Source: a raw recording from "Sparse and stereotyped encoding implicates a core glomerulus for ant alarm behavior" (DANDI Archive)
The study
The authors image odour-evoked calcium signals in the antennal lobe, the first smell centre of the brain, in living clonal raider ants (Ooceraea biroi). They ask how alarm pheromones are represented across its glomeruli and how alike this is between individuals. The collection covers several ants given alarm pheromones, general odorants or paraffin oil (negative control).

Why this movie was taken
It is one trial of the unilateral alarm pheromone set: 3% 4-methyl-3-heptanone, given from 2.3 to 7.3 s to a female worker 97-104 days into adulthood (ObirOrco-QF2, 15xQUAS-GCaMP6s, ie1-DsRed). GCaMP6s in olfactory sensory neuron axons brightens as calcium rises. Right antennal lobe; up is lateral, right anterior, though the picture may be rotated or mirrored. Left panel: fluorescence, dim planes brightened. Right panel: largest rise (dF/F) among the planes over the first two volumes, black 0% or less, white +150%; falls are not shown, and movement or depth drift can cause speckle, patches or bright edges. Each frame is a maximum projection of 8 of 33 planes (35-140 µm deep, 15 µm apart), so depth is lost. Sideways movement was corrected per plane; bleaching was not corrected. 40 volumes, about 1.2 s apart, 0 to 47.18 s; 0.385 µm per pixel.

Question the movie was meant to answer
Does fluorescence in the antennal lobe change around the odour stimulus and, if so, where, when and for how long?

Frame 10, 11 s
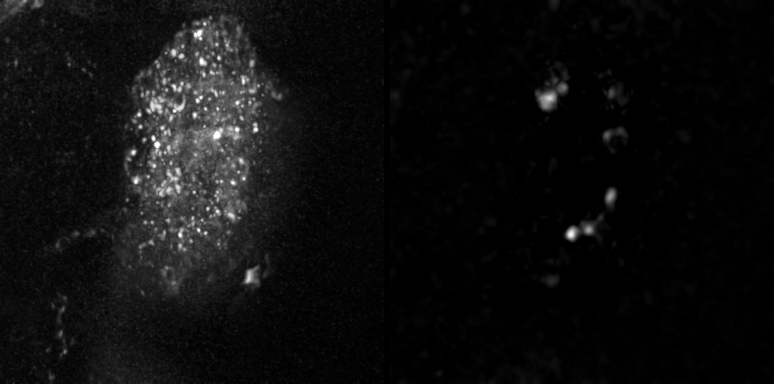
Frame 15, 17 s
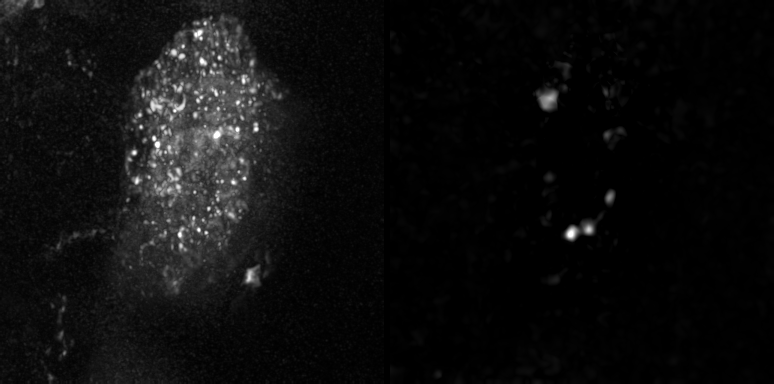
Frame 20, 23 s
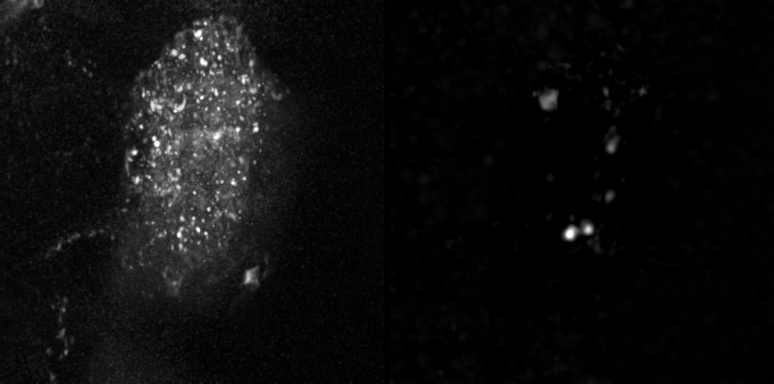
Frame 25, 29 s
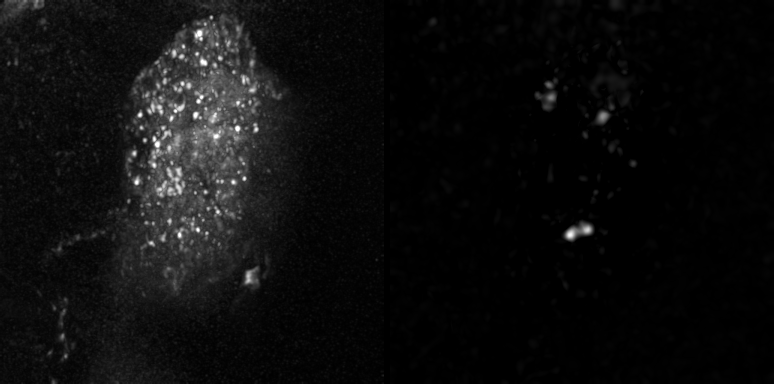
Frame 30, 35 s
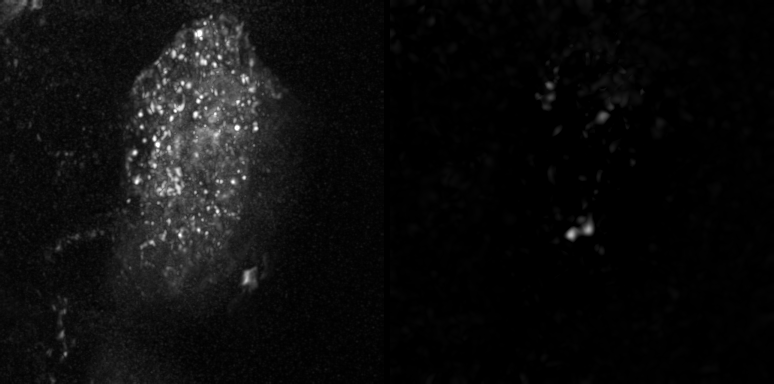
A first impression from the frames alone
Calcium rise that emerges around odour offset and far outlasts the odour. Seen: the left member first appears as a small spot at 8 s, just after odour offset (7.3 s), is strongest at 12-13 s, and still holds some signal at 47 s. Patches that rose during the odour are mostly faded by 29 s. The pair keeps its place, and it survives as two separate spots through the tissue shift at 33 s. Established: all these axons carry the same indicator, so GCaMP6s decay alone does not readily explain different time courses. Inference: this could be a prolonged off-type or after-response of one or two receptor classes, which would leave a sensory trace of alarm. Residual odour, release from presynaptic inhibition, spontaneous activity or lasting depth drift are alternatives. My earlier notes record no rise here in another trial of this ant, so the link to the odour is unproven.

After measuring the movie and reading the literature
One-trial, late and long glow in ant smell axons
In one of two recordings of the same ant smelling the same alarm pheromone, two tiny neighbouring spots of smell-nerve endings lit up a few seconds later than the other responses and stayed lit for about half a minute; in the other recording they stayed dark, so a link to the odour is not shown.

What counts against an odour link comes first. The pair lit up in 1 of 2 trials of this ant with this odour. In the repeat, the two other odour patches returned with similar size and timing, but both pair sites averaged 0% in frames 10-28, against 124% and 93% here. Within 8 pixels nothing exceeded 10% from 8.5 s on, and image similarity indicates nearly the same depth. Paraffin oil trials and the full 33-plane stack, both needed, were not available.

Seen. Two small structures in the lower antennal lobe, an arc with a bright punctum and a separate punctum about 7 um away, brightened together in raw fluorescence. They were at baseline through most of the pulse, reached half of peak at 10.9 s, held a plateau to about 25-30 s and kept 24-28% at the end. Their half-height span was 29 s, against 10 and 21 s for two patches that rose during the pulse. At onset they were the largest change in the lobe, rising 3.1 and 2.6-fold while 35 neighbouring puncta ranged from 0.67 to 1.47-fold. They were the only spots of this kind in the movie.

Inferred. This is best read as local axonal calcium rather than focus. With 8 planes 15 um apart, a very local depth shift is not fully excluded, and gradual drift makes the signal after about 35 s unreliable.

'Off' is weaker than it looks. Ordinary patches began 2.5-3.7 s after nominal odour onset and stayed near peak until about 12 s. Odour probably arrives and leaves late, so 'delayed and prolonged' is secure for this event, but 'triggered by offset' is not.

The other four movies are weak tests. In this ant's heptanol trial the sites stayed at 6-11%; a 40-58% rise within 8 pixels of the right site belonged to a neighbouring punctum in a moving movie. The other ants jittered, had another odour or could not be matched.

The best account is a trial-specific event in a few axons, spontaneous or unreliably provoked. Clean spontaneous counterparts were not found either: one late event in each other trial of this ant coincides with tissue change or movement.

Nearest known work opened: fly sensory axons show off and prolonged calcium classes; locust second-order neurons show persistent OFF activity. What remains new is one unrepeated half-minute event in an adult ant. The same group's follow-up counts only regions responding in at least two trials; the dataset's own paper could not be read. A sensory trace of alarm is not supported.

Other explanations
1. Delayed, prolonged odour response of one or two receptor classes that fails in some trials: about 25%. For: timing, long decay, small compartments. Against: 1 of 2 trials only. A true OFF response is not established: ordinary patches start 2.5-3.7 s after nominal odour onset and stay near peak until about 12 s, so odour may reach and leave the antenna late, and the pair may have begun before odour left.
2. Depth drift or focus bringing bright puncta into an imaged plane: about 12%. For: only 8 planes 15 um apart, slow drift, bright puncta everywhere, other puncta changed by up to 1.47x and 0.67x. Against: those changes are far below 3.1x and 2.6x, and no sudden image change at onset. Drift probably shapes the signal after 35 s.
3. Lingering odour or contaminated delivery: about 5%. It should prolong other patches too; the upper oval was at zero by 33 s, though the upper-left patch declined slowly.
4. Local loss of calcium control or photodamage: about 3%; not testable here.
GCaMP6s decay alone is insufficient: it is of the order of a second or two (established knowledge) and the upper oval in the same movie fell much earlier.

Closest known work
Nearest: PMC5960692 (passages opened): Drosophila sensory-axon calcium in glomeruli has on, off and prolonged classes (medians 25, 44, 27%), back to baseline within the 20 s recording. Same: axonal calcium starting at or outlasting odour end. Left as new: only the species, the half-minute span and the failure to repeat, in one event.
PMC13066794 (passages opened): persistent OFF activity in locust antennal lobe and mouse bulb; says pure OFF responses are seldom observed at the sensory-neuron input. Differs: second-order neurons.
PMC11265976 (opened): same ant, indicator and odours; reproducible glomeruli only.
PMC13733831 (abstract only): spontaneous GCaMP6s transients, slower and longer by mid-metamorphosis, in sensory neurons of O. biroi PUPAE. Differs: stage.
PMC3499765 (one passage): dynamics depend on receptor type; no half-minute event in that passage.
PMC9941220 (passages opened): behaviour only.

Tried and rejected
Display or ratio artefact: rejected, raw panel shows it. Projection, averaging, excerpting: the onset cannot be made by averaging (every volume shown) or by the brightest-plane projection alone, since raw brightness doubled at the site; but 8 of 33 planes at 15 um spacing could turn a local depth shift into a rise, and per-plane data were not available. Sideways movement: under 0.4 px at onset. Misalignment as cause of absence in the repeat: 8 px search after local alignment and depth matching; still absent. Positive control: the same method finds the upper-left and upper-oval patches in both trials. Identical fluctuations as proof of one axon: not found (0.05). Late spots as proof of spontaneous activity: not usable because of jitter or tissue change. A late spot in another ant (136,207; rise about 12-16 s) was seen in a jittery movie and cannot be matched.

